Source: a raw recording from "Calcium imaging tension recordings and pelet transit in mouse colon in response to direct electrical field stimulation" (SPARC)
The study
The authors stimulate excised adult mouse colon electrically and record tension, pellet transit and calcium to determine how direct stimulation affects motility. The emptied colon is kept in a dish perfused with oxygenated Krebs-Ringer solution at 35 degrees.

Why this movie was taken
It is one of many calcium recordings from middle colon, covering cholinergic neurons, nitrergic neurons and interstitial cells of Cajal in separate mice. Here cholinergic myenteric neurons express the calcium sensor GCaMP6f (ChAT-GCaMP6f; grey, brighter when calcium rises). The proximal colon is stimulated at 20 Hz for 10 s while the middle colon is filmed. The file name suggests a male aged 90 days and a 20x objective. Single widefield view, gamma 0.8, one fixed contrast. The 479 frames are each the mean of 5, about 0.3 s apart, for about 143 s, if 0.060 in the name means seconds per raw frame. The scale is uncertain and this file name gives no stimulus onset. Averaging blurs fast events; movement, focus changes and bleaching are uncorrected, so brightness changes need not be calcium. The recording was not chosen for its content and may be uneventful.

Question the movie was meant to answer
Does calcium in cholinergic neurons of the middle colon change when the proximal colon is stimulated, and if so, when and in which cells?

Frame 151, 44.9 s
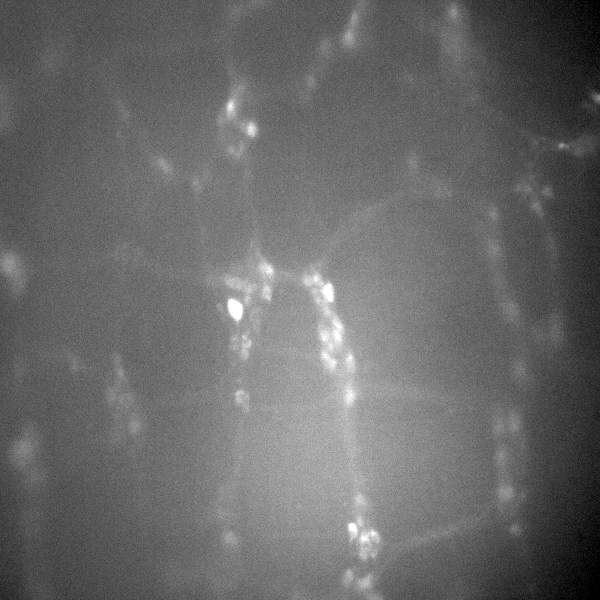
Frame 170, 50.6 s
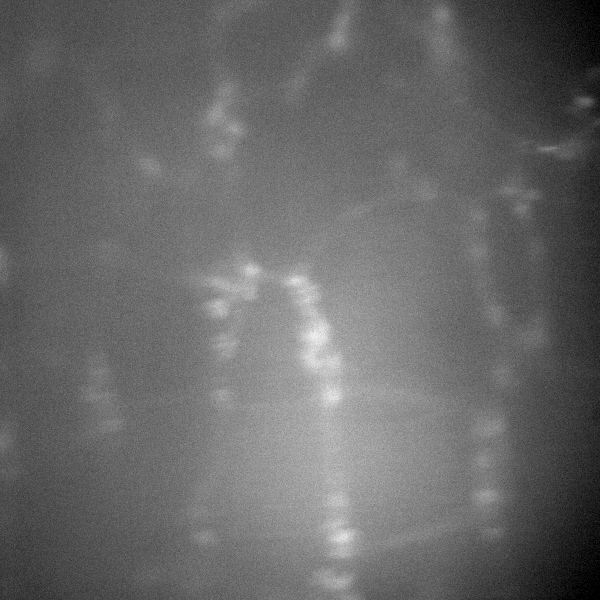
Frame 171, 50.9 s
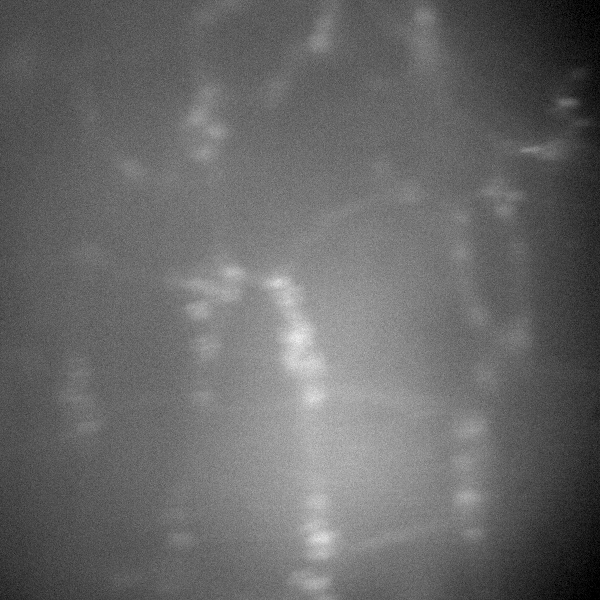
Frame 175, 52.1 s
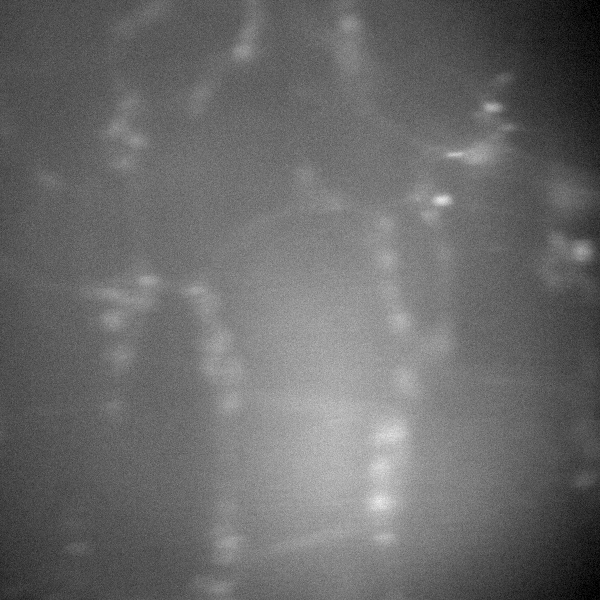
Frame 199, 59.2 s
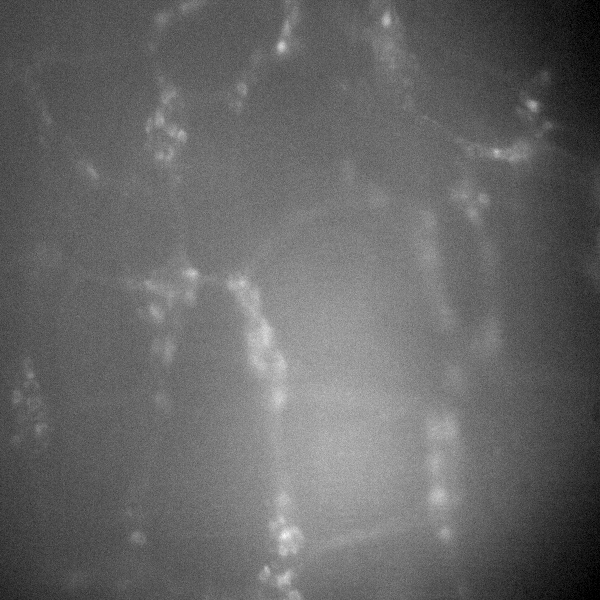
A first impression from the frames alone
Evoked recruitment appears confined to one side of the field, with none named in the far flank. Seen: the early responders lie in the sparse chain, the upper ganglion, one central ganglion and the connecting-strand tip of the other. The late pair lies in the lower ganglion of the central chain. No far-flank neuron was identified as responding, although its somata are resolvable at 40.7 s and can flash at other times (52, 68, 116 and 130 s). The later jolt drags the wall toward the side holding the responders. Inference: excitation may attenuate along the gut over a few chains, or the axons may target particular ganglia. If the chains are circumferential, the responding side may be the oral one. The far flank blurs later in the train, so weak responses there could be missed.

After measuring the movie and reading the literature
Few neurons respond, and only mid-field
When the upper colon was shocked, 11 of 37 nerve-cell spots in the middle of this view stayed lit but none of 16 at the right edge or 14 at the left did, a cluster that chance could give, since responders filled the view in the other recordings.

Tests that could not be run come first: no repeat trial of this field, no refocus on the flank, and no recorded oral-anal axis. At ganglion level the flank's silence is not beyond chance (0.20). So no claim about wiring or spread can be made.

What is seen is a band of responders. After local motion correction, 11 of 37 mid-field soma-like units respond through much of the train, against 0 of 16 in the far flank and 0 of 14 at the left. Several rise together at frames 123-124. The flank is not blind territory: its cells flash at frames 116-123, 228, 388 and 435. But two flank cells rise briefly during the train, at 134-136 and 143, about what their spontaneous rate would give. So "no sustained flank responder" holds, "none" does not, and "one side" is wrong because the left is equally empty.

Could the data handling have produced it? Five-frame averaging dulls brief events but cannot erase sustained ones. Defocus can hide weak flank responses: sharpness falls from 3.34 near frame 135 to 2.05 by 164. It can also create false ones: two later control windows give 13 and 7 of 82 mid-field ROIs, against 14 at the train and 0-4 in six others. The case therefore rests on the step-like individual traces.

Fading along the gut is a poor explanation. A matching paper draws the oral end on the left, where nothing responded, though this movie's axis is inferred. In four other movies, one cholinergic and three nitrergic, sustained responders occur in every fifth of the field; control windows are nearly empty in three, but one nitrergic movie shows 25 of 377 in a control window.

Strands to both edges brighten while an off-strand line barely changes. That line is no focus control, one strand seems to start early, and local cells may supply the signal, so this is suggestive only.

The ordinary account is sparse recruitment. PMC11937701, probably the source, reports fast responses in some but not all cholinergic neurons. A silent patch also exists mid-field: 0 of 6 units in the lower right central ganglion. New here is only the position of responders in one field.

A correction: Methods give 20 frames per second and stimulation at 30 s, so displayed frames are probably 0.25 s apart. Responses then start near 30.5 s and fall near the end of a 10 s train; the jolt follows.

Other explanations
(a) Excitation attenuates along the gut within this field: about 5%. For: far flank lacks sustained responders. Against: the paper's schematic puts oral on the left, where 0 of 14 units respond; no such edge loss in the other movies. This movie's axis is not recorded, and the left edge is also blurred.
(b) Axons target particular ganglia, or flank ganglia lack the responding subtype: about 12%. For: strands to the flank brighten; p=0.023 per unit. Against: p=0.20 by ganglion cluster; one trial; strand signals may be partly focus or come from local cells.
(c) Flank responses hidden by blur, dim light or brevity: about 12%. For: flank sharpness falls from 3.34 near frame 135 to 2.05 by 164; two brief rises were found; two mid-field responders had mean changes no larger than the flank maximum. Against: flank was sharpest at 130-140, when many responders were high.
(d) All responses are motion or focus artefacts: about 1%. For: some late pseudo-onset windows give 13 and 7 of 82 ROIs. Against: synchronous cell-sized steps at 123-124 with flat neighbours.

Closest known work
PMC11937701, passages opened: nearest. Same preparation and stimulus; partial, fast cholinergic recruitment before contraction. Left as new: only the position of responders in this one field and the strand brightening.
PMC4639702, passages opened: GCaMP3 in mouse colon, many cells, motion tracking, oral and anal stretch; oral elongation appeared to suppress some neurons. Differs: no proximal electrical train found in the passages read.
PMC8365335, not opened, abstract opening only: ChAT-GCaMP6f imaging of synaptic circuits; spatial spread not checked.

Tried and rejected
Rigid registration alone was not relied on; local flow was added. Slow rises at (527,425) and (533,370) largely follow flank focus, with residual means of +2.2 and +2.1. Events at frames 116-120 in flank, arc, left and upper cells precede the joint rise at 123; left as probably spontaneous, though five such events just before the train were not explained. The hand-counted 0/22 vs 12/50 was replaced by automatic merging. The first other-movie counts had no control window; a check added one. Onset histograms in other movies are smeared by focus and not used. A full-registration run crashed for memory. Searches gave no positional map.

